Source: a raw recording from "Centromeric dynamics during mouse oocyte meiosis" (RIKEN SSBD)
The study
Confocal time-lapses of mouse oocytes in meiosis, on SUMO, PIAS ligases, Sgo2 and PP2A at centromeres, and on centromeric cohesion.

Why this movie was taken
It is one of several recordings of oocytes expressing a two-tag fusion at kinetochores. Here it is mEGFP-Rec8f-mCherry-CENP-C, by its name with a cleavable Rec8 fragment between the tags; companion movies use a version named as non-cleavable (nc). By this design, a cut in the fragment should separate mEGFP from the mCherry-CENP-C part. Left panel: fluorescence, maximum projection of 5 planes 3.9 µm apart; green is mEGFP, magenta mCherry (probable, as the archive's colour key seems copied from another set), and overlap looks white. Right panel: transmitted light, middle plane. 0.138 µm per pixel, field 35 µm; 165 frames about 2.03 min apart, 0 to 332.7 min. The meiotic stage at the start is not recorded. Whole-field jumps are probably re-centring. Images are smoothed (gamma 0.8) with fixed contrast per channel, so a weak channel may show mostly background; bleaching is uncorrected, one frame is missing (black), and planes are widely spaced. The movie was not chosen for its content and may be uneventful.
Question the movie was meant to answer (inferred): do the mEGFP and mCherry signals at kinetochores change relative to each other during meiosis, and if so when?

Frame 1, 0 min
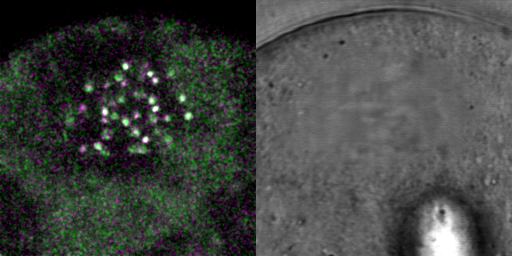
The oocyte is most likely in meiosis I, with its chromosomes in or near a spindle and the cleavage sensor still largely intact. In mouse meiosis I, 20 bivalents carry 40 kinetochores, and cohesin containing Rec8 holds them together. At anaphase I the APC/C destroys securin and cyclin B1, which frees separase to cut Rec8 along the chromosome arms. Sgo2 and PP2A keep centromeric Rec8 dephosphorylated and resistant, so sister chromatids stay joined until meiosis II.

CENP-C anchors the sensor at the inner kinetochore. A cut within the Rec8 fragment should release mEGFP and leave mCherry behind, so a falling mEGFP-to-mCherry ratio would report separase activity there, while parallel loss would suggest bleaching, defocus or detachment.

Some 30 to 40 kinetochore spots are spread over about 15 µm near the cortex, and many carry both tags. Their unequal balance probably owes much to noise and sparse planes, so it is not evidence of cleavage. The spots lie in a smooth, granule-poor zone with no distinct nuclear envelope or nucleolus, which suggests that the nucleus has broken down and a spindle region excludes organelles. They form neither a tight plate nor two separated sets, which fits prometaphase I or a tilted metaphase spindle. The cytoplasmic haze is probably unbound fusion plus background.

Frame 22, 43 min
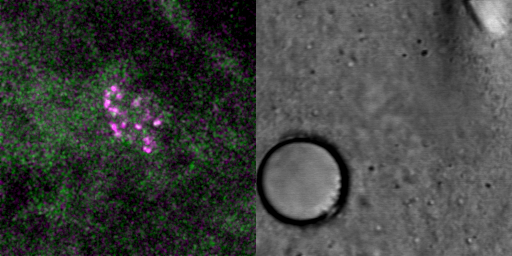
The oocyte goes through anaphase I, and separase has probably cut the sensor as the homologs part. Until 20 min kinetochores stay spread in one group with both tags. At 22 min the group is stretched to about 17 µm and an outer row is pulling toward the cortex, yet both sides still carry balanced tags. By 24 min two sets lie about 15 µm apart, and the mEGFP-to-mCherry ratio has fallen in both from about 1.0 to 0.6. Most of the loss thus falls within about 2 min, with or just after the first parting. The ratio sinks further, to about 0.5, between 32 and 43 min, so cutting probably continues. Bleaching or defocus fits poorly, because mCherry-CENP-C holds its brightness and cytoplasmic mEGFP haze remains.

The start was thus probably late metaphase I. The cut shows separase working at kinetochores, not loss of sister cohesion: in other mouse oocytes meiosis I separase cleaves centromeric Rec8, changing how sister kinetochores attach, while the pericentromeric pool is protected (PMC8629431).

The surface is notched from 26 min, probably where the first polar body is forming. The retained set is tighter by 43 min, still mCherry-dominated; the outer set is out of view.

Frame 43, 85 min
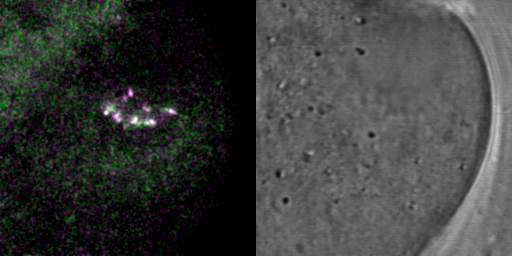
The retained kinetochores regain intact sensor, which suggests that separase has been switched off again as the oocyte enters meiosis II. The mEGFP-to-mCherry ratio is still about 0.6 at 57 min, then climbs gradually through about 0.75 near 65 to 75 min to roughly 0.9 to 1.0 by 77 to 85 min, when both tags coincide at many spots. Returning mEGFP argues further against bleaching as the cause of the earlier loss.

Both tags move: mEGFP on the set rises by roughly 40 per cent while mCherry falls by about a third. A cut fragment cannot rejoin, so uncut fusion, newly made or from the cytoplasm, has probably loaded onto kinetochores, and some mCherry-only remnant may have left in exchange, although focus could account for part of the mCherry fall. From other work, separase is active only briefly at anaphase I and is then held inhibited, mainly by cyclin B1-Cdk1 at the passage into meiosis II (PMC12436617), which would let that fusion persist.

Meanwhile the kinetochores flatten from a loose cluster into a curved band about 10 µm long beneath the cortex. No nucleus is apparent, so they are probably aligning on a forming meiosis II spindle, though the spindle is unlabelled.

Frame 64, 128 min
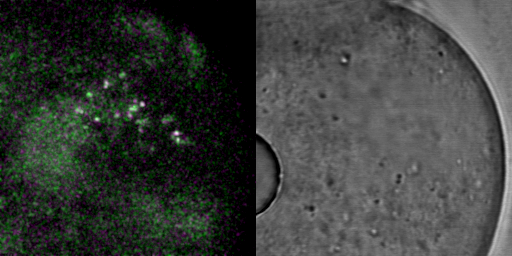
The retained kinetochores spread out and keep their regained mEGFP, which fits prometaphase II with separase still held inactive. From 93 to 105 min the compact band breaks into separate clusters. Around 120 to 124 min many spots string out along a slanting arc roughly 14 µm long, and by 128 min they form a looser array of about 14 by 8 µm. I therefore correct my earlier reading: the band at 85 min was not the start of stable alignment. More likely, the chromosomes are being redistributed by microtubules while the unlabelled meiosis II spindle assembles. The arc could also be a broad belt or plate seen nearly from the side, so a turning spindle may contribute.

Spots carry nearly balanced tags or lean toward mEGFP, the opposite of what a second cut would give. Both tags are dimmer per spot than at 93 min, mCherry somewhat more so, so bleaching or defocus probably contributes, and stronger mCherry loss could mimic further loading of uncut sensor. A rounded body pressed against the oocyte at 105 to 122 min is probably the first polar body, consistent with completed meiosis I.

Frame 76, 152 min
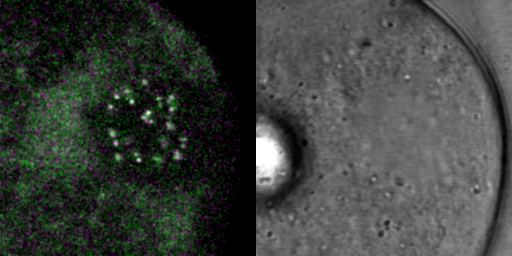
The retained chromosomes go from a slanting scatter to a rounded, ring-like array, which fits prometaphase II as the spindle grows and pushes them to its surface. At 128 to 132 min the kinetochores still form an irregular, slanting scatter. They gather into a rounder group by 136 to 140 min, and from 144 min many lie around a sparse centre, in a ring about 12 to 13 µm across with several spots inside.

The ring sits in a smooth, granule-poor region, as expected if spindle microtubules exclude organelles. In meiosis I mouse oocytes, chromosomes form a similar belt around the spindle before aligning, and something comparable is probably happening here. Rotation is an equally good explanation for much of the change: a broad belt or plate turning from a nearly side-on to an end-on view would open from a slanting band into a ring in the same way, and the oil droplet's focus changes strongly over these frames.

Most spots still carry both tags, with no lasting shift toward mCherry-CENP-C; the ratio stays near 1.2. The sensor therefore gives no sign of a second cut, consistent with separase remaining inhibited while chromosomes rearrange.

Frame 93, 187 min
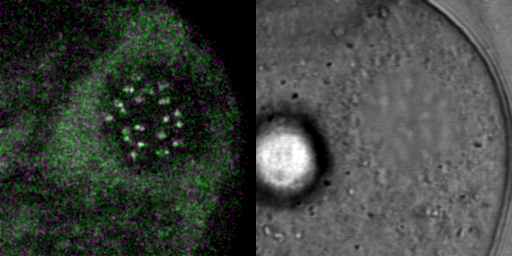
The retained chromosomes settle into a rounded array that slowly draws together, probably a metaphase II plate forming and seen nearly end-on. The central cluster and surrounding spots still shift at 158 to 164 min. From about 170 min, kinetochores stay within one disc with only local rearrangement, and its widest span narrows from about 12 to 13 µm at 152 to 170 min to about 11 µm by 187 min. Such narrowing is expected as the last chromosomes congress and the plate becomes compact. Roughly 20 to 25 spots are resolved at 187 min, as expected if many of the 40 sister kinetochores overlap in pairs along the viewing axis.

I now favour this over the prometaphase belt proposed at 152 min, because the array persists as one disc, although wide planes leave its depth uncertain. Around it, a rounded zone about 15 µm wide becomes better defined, nearly free of granules and cytoplasmic fusion haze, probably where the spindle excludes organelles.

Both tags remain on most kinetochores, so the sensor still reports no second cut. In mouse oocytes, Emi2 restrains the APC/C at metaphase II (PMC1794241), keeping cyclin B1 high and separase inactive; the start of that arrest would explain this stability.

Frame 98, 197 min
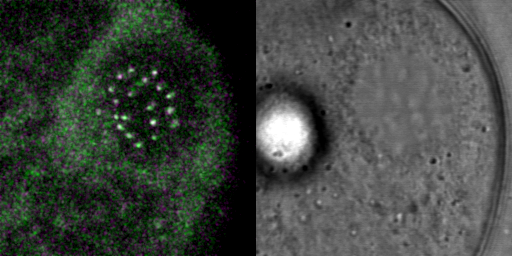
The oocyte holds its chromosomes in place with separase apparently inactive, as expected of metaphase II arrest. The kinetochores keep to a rounded array about 10 µm across, within a similarly stable granule-poor spindle zone. Individual spots shift between frames, but the array neither tightens nor splits into two sets.

At 197 min about 20 kinetochore spots are resolved, the number expected if 20 pairs of sister chromatids face the viewer with their two kinetochores nearly superimposed. Several spots look doubled at 187 and 195 min, so small tilts probably uncover the sister partner at times, although noise and wide planes make this tentative. Faint pale bodies in the spindle zone are probably the chromosomes themselves, spread across a similar area, which also supports an end-on plate.

Most spots still carry both mEGFP and mCherry-CENP-C. Their balance flickers without a lasting shift, so the sensor shows no second cut.

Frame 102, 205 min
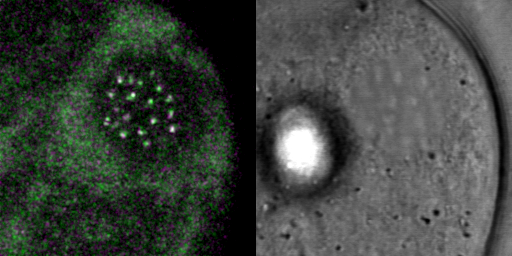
The oocyte remains apparently arrested in metaphase II, with sister chromatids still joined and separase showing no sign of renewed activity. About 20 kinetochores lie in a rounded array now 9 to 10 µm across, against about 12 µm at 170 min. Both of its axes have shortened, so the plate has probably become more compact and has not merely tilted. Neighbours make small shifts relative to one another without splitting into two sets, as expected if attached microtubules keep adjusting a plate seen nearly end-on. Most spots still carry both mEGFP and mCherry-CENP-C, and none of the changes in balance lasts.

The pale bodies thought to be chromosomes fade at 201 to 203 min and are visible again by 205 min, while the kinetochore array persists throughout. The large bright droplet in the cytoplasm, probably oil left by microinjection, also changes appearance over these frames. A focus shift therefore explains both better than chromosome condensation or movement would, and it probably adds to the flicker in kinetochore brightness. The granule-poor spindle zone keeps its place near the cortex, so its organisation appears stable.

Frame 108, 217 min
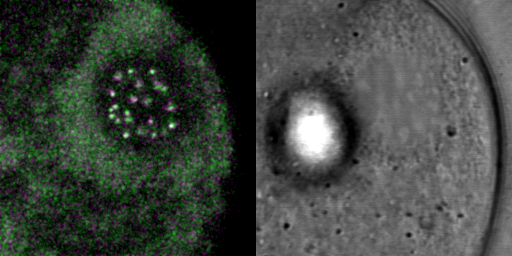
The oocyte remains apparently arrested in metaphase II, with no sign that separase has been reactivated. Its kinetochores keep to an array about 9 µm across and make only small local shifts. Between about 20 and 27 are resolved in different frames, and a few close pairs lie near the array's edge at 215 to 217 min. This variation fits sister kinetochores passing in and out of overlap in a nearly end-on plate, though focus and noise also affect the count. Most spots carry both tags, and changes in their balance do not persist.

The cytoplasmic signal forms a collar around the dark spindle zone and is weaker deeper in the oocyte. Freely diffusing protein should enter a spindle fairly readily, so some of this haze may instead come from fusion associated with membranes or from organelle autofluorescence. My earlier reading of the haze as simply unbound fusion plus background was therefore probably incomplete.

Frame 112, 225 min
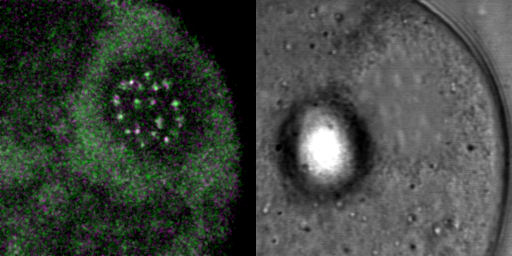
The oocyte continues to hold its chromosomes in what looks like metaphase II arrest, and separase shows no sign of renewed activity. Kinetochores stay in a disc about 9 µm across that neither tightens nor splits. Neighbouring spots still shift slightly, as expected if attached microtubules keep making small adjustments. About 20 kinetochores are resolved at 225 min, still consistent with sister pairs nearly superimposed in an end-on plate.

The pale bodies in the spindle zone are sharper at 225 min and occupy much the same area as the kinetochores, which strengthens their identification as chromosomes. Their clarity probably reflects focus rather than a change in condensation.

Most kinetochores retain both mEGFP and mCherry-CENP-C, with no lasting shift in balance. Intact sensor has thus persisted for more than two hours since mEGFP returned, in contrast to its abrupt loss between 22 and 24 min at anaphase I. That fits sustained separase inhibition, although continued loading of uncut fusion could mask very slow cutting.

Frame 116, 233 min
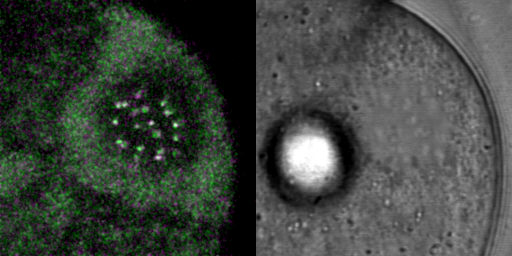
The oocyte still appears to be holding its sister chromatids together in metaphase II, with no sign of separase reactivation. Its kinetochores stay in a disc about 9 µm across inside the same granule-poor spindle zone, and they make small local shifts without parting into two sets.

At 231 min mEGFP on the spots dims by about a fifth while mCherry-CENP-C hardly changes, bringing the ratio to about 1.0, but by 233 min it is back at about 1.2. Such rapid recovery argues against cutting, since after anaphase I mEGFP took more than 20 min to begin returning. The pale chromosome bodies also fade around 231 min and the oil droplet changes appearance, so a focus shift, together with noise in the weak signal, is the likelier cause.

Several close pairs, about 1 µm apart, are resolved near the edge of the array at 233 min. They may be sister kinetochores uncovered by a slight spindle tilt, although neighbouring chromosomes could look the same.

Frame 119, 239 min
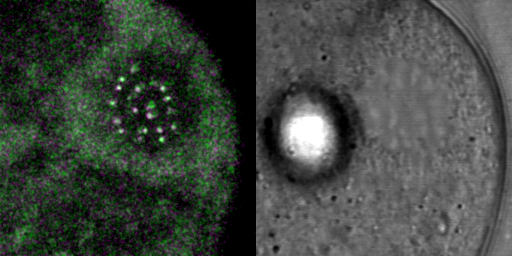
The oocyte shows no new transition: it still appears to be arrested in metaphase II, with its sister chromatids together and separase inactive. About 20 kinetochores stay in a disc 9 to 10 µm across, and the granule-poor spindle zone keeps its extent. The array and the oil droplet shift together between frames, so this is displacement of the whole field rather than spindle migration.

Within the disc, kinetochores make small rearrangements. Several line the rim at 239 min, but as many lie nearer the centre as an evenly filled disc would hold, much as at 233 and 237 min. There is therefore no clear rosette, and nothing suggests a return to prometaphase. Chromosomes spread through the whole disc fit a settled metaphase plate seen nearly end-on.

Most spots still carry both mEGFP and mCherry-CENP-C. A few lean toward mEGFP at 239 min, within the usual flicker and opposite to what cleavage would produce.

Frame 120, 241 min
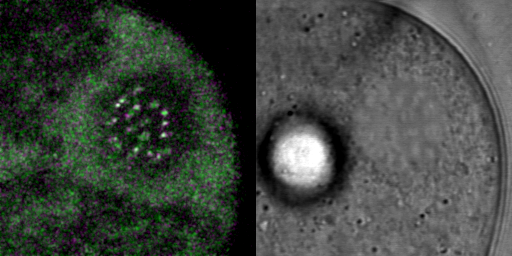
The oocyte shows no new transition and still appears to be arrested in metaphase II, with sister chromatids together and separase inactive. Its kinetochores stay in one disc about 9 µm across. The disc, cortex and oil droplet are displaced in the same direction, so the spindle has not migrated through the cytoplasm.

The kinetochores remain spread through the disc, with several in the interior and a row along one edge, in about the same proportion as 2 min earlier. This is what small adjustments of microtubule attachments within a stable plate would give. Part of the visible change is probably focus, since many spots are dimmer, the pale chromosome bodies are fainter and the droplet looks different.

Both mEGFP and mCherry-CENP-C remain on many spots, and some of the dimmer ones lean toward mEGFP. The sensor therefore gives no sign of a second cut.

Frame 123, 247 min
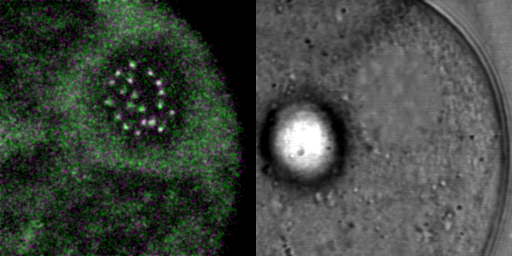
The oocyte shows no new transition and still appears to be arrested in metaphase II, with sister chromatids together and separase inactive. About 20 kinetochores are resolved at 247 min in a disc 9 to 10 µm across, again the number expected if 20 sister pairs are nearly superimposed in an end-on plate. The disc neither tightens nor splits, and the granule-poor spindle zone around it keeps its extent.

Kinetochores are scattered through the disc at 243 and 245 min. At 247 min a row follows part of the rim, but the share lying inside is unchanged, so the plate keeps the same overall organisation while neighbours shift slightly. Small adjustments of microtubule attachments would do this, and tilt and focus may contribute.

Most spots carry both mEGFP and mCherry-CENP-C. One spot at 245 min and a few near one edge at 247 min lean toward mCherry-CENP-C, but their neighbours stay balanced. Separase activation at anaphase I changed most kinetochores together, so this looks like flicker and not cleavage.

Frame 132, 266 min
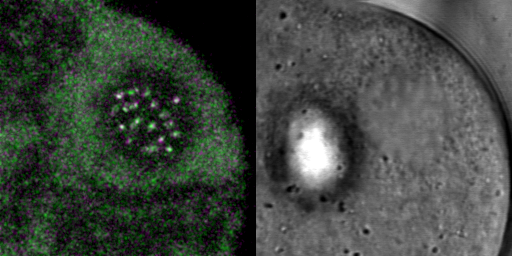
The oocyte still appears to be arrested in metaphase II, with sister chromatids together and separase inactive. Roughly 20 kinetochores stay in a disc about 9 µm across and remain spread through its interior and rim from 252 to 266 min, which supports a plate that keeps a stable organisation while microtubule attachments probably make small adjustments. Close neighbours along one edge at 266 min may include partly separated views of sister kinetochores, but no two sets form.

Both mEGFP and mCherry-CENP-C remain on many kinetochores. Individual spots lean either way at 266 min, without the near-synchronous mEGFP loss seen at anaphase I. The cytoplasmic collar around the spindle holds nearly the same brightness over these frames, and the array lies close to the centre of the dark zone it encloses. There is thus no build-up of released mEGFP beside the spindle, as expected if the sensor stays intact. The oil droplet becomes narrower and blurrier, which suggests a small change in focal level.

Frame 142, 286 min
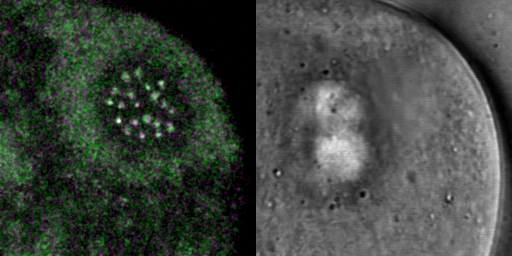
The oocyte still appears to be arrested in metaphase II, with sister chromatids together and separase inactive. About 20 kinetochores are resolved at 286 min in a disc about 9 µm across, matching 20 nearly superimposed sister pairs in an end-on plate. From 280 to 286 min much of their arrangement remains recognisable, so many chromosomes keep the same neighbours while making small shifts. This fits chromosomes held by stable microtubule attachments better than a plate that is repeatedly reshuffled, and some earlier apparent rearrangements may partly have been changes of focus.

Most kinetochores carry both mEGFP and mCherry-CENP-C. Several look broader and lean toward mEGFP at 286 min, the opposite of what cleavage would give. Focus has probably drifted, since the pale chromosome bodies blur and the oil droplet gradually resolves into two lobes, perhaps overlapping droplets at different depths. The collar of cytoplasmic signal still surrounds the dark spindle zone.

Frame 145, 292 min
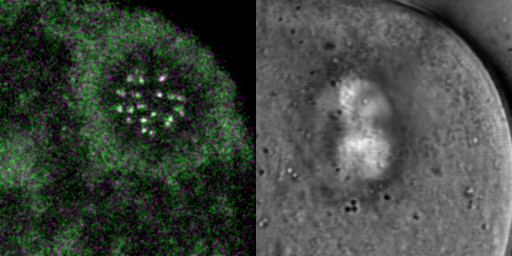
The oocyte shows no new transition and still appears to be arrested in metaphase II, with sister chromatids together and separase inactive. Roughly 20 kinetochores stay in a disc about 9 µm across, which neither tightens nor splits inside the dark, granule-poor spindle zone. The disc, its cytoplasmic collar and the oil droplet shift together between frames, so the spindle keeps its place in the cell.

Kinetochore spacing changes locally, and by 292 min several spots form loose rows with neighbours 1 to 1.5 µm apart. A slight spindle tilt could partly uncover sister kinetochores this way, but the count does not clearly rise, so these may simply be neighbouring chromosomes. The arrangement of 286 min is hard to follow through to 292 min, which weakens my suggestion that neighbours are stably kept.

The broad, mEGFP-leaning spots of 286 min are sharper now, which favours focus as their cause. Most kinetochores carry both tags, and a few lean toward mCherry-CENP-C beside balanced neighbours, so the sensor shows no second cut.

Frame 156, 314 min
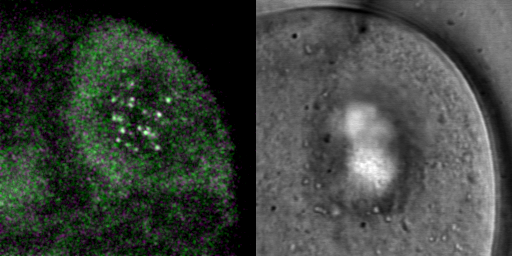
The oocyte still appears to be arrested in metaphase II, with sister chromatids together and separase inactive. Roughly 20 kinetochores stay in one array about 8 by 10 µm, and no two sets part. They lie scattered in a disc up to 300 min, then from 304 min look more unevenly spaced, with loose slanting rows clearest at 306 to 310 min. A modest spindle tilt could cause this, as could chromosomes shifting within the plate.

The clearest change is around the spindle: the dark zone excluding cytoplasmic fusion haze gradually loses contrast from about 294 min and is partly filled by 304 to 314 min. Over the same time the array comes to lie about 2.5 µm off the centre of the zone, having been nearly central before 290 min. Spindle breakdown is unlikely, because the kinetochores keep their grouping and number. A tilted spindle seen with changing focus would give the rows, the off-centre plate and haze from cytoplasm above or below it together.

Most kinetochores still carry mEGFP with mCherry-CENP-C. A few lean toward mCherry at 300 to 306 min but this does not spread or last, so the sensor reports no second cut.

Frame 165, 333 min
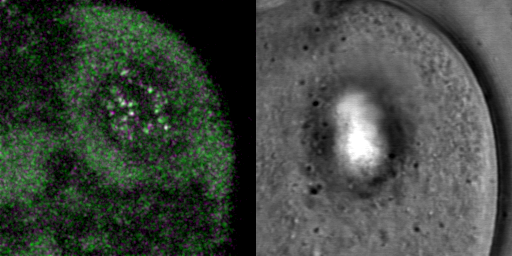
The oocyte ends the recording apparently arrested in metaphase II, with sister chromatids together and separase inactive. Roughly 18 to 20 kinetochores stay in an array about 7 by 9 µm, slightly smaller than at 286 min. At 333 min they lie mostly on either side of a sparse centre, but the array has not widened and mEGFP persists on both sides, so this is not anaphase II; a tilted plate or a passing arrangement would explain it.

The dark spindle zone that had partly filled by 314 min stays partly filled, although its outline looks broader and more regular at about 321 to 329 min. It persists around an intact array, which supports a focus or tilt change over spindle breakdown, and the oil droplet's lobes blur together over the same period.

A few kinetochores look pinker in balance at 325 min, toward mCherry-CENP-C, but the array's overall ratio stays at its usual level of about 1.2. The sensor thus reports one probable cleavage, beginning between 22 and 24 min at anaphase I. After mEGFP returned by 77 to 85 min, no second cut is visible for over four hours, consistent with Emi2-dependent arrest, though continued loading could hide slow cutting.

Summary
When separase becomes active, it should cut the Rec8 fragment and release mEGFP, leaving mCherry-CENP-C at kinetochores. From other work, APC/C-driven loss of securin and cyclin B1 activates separase briefly at anaphase I (PMC12436617), while Sgo2-PP2A protects pericentromeric Rec8.

The oocyte was probably in late metaphase I at the start. At 22 min the kinetochore group was stretching apart with both tags still balanced. By 24 min it had formed two sets whose mEGFP-to-mCherry ratio had fallen from about 1.0 to 0.6, consistent with anaphase I and sensor cutting. In the retained set the ratio reached about 0.5 at 32 to 43 min, then climbed back to about 1.0 by 77 to 90 min, through rising mEGFP and falling mCherry. Uncut fusion probably loaded once separase was inhibited again.

The retained kinetochores changed from a curved band at 85 min to a slanting arc and loose array by 120 to 128 min and a ring by 152 min. From about 170 min they formed a disc, probably a metaphase II plate seen nearly end-on, that drew in from about 12 µm to 10 µm by 205 min and slightly further later. No anaphase II or second mEGFP loss was visible by 333 min, which fits metaphase II arrest.

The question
The movie answers it for one oocyte. The balance changes twice: it falls at most visible kinetochores between 22 and 24 min, as they separate into two sets, and it recovers gradually between about 50 and 90 min. From 187 to 333 min the ratio stays flat near 1.2, with frame-to-frame flicker only.

Companion recordings support cutting. In one oocyte with the non-cleavable version, the ratio stays near 1.0 on both sets through anaphase I. In three more oocytes with the cleavable version, no anaphase occurs and the ratio drifts only slightly upward over 5.5 h, so bleaching does not remove mEGFP selectively. One cut and one control anaphase are a small sample, and separase itself was not perturbed.

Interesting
1. mEGFP returns to kinetochores within about an hour of its loss, while mCherry on the same set falls by about a third. CENP-C fusion may therefore load and exchange at meiotic kinetochores. I am fairly confident of both changes but not of the source. Photobleaching kinetochores, with and without a translation inhibitor, would separate exchange of existing protein from new synthesis.

2. After anaphase I, the kinetochores go from a compact band to a scatter, a ring and then a disc that tightens. Chromosomes may disperse over the growing meiosis II spindle before aligning. The tightening to about 205 min shortens both axes, so it is probably real compaction; later narrowing is mostly along one axis and could be tilt, and rotation could explain much of the change from arc to ring. Labelled tubulin and DNA with closely spaced planes would test it.

3. A collar of cytoplasmic signal surrounds the dark spindle zone, as at 225 and 266 min. Fusion may associate with membranes or organelles there, or organelles may autofluoresce; in meiosis I mouse oocytes, endoplasmic reticulum and mitochondria form layers around the spindle (PMC6959240). The pattern is clear, but its cause is uncertain. Uninjected oocytes and ER or mitochondrial markers would distinguish these possibilities.

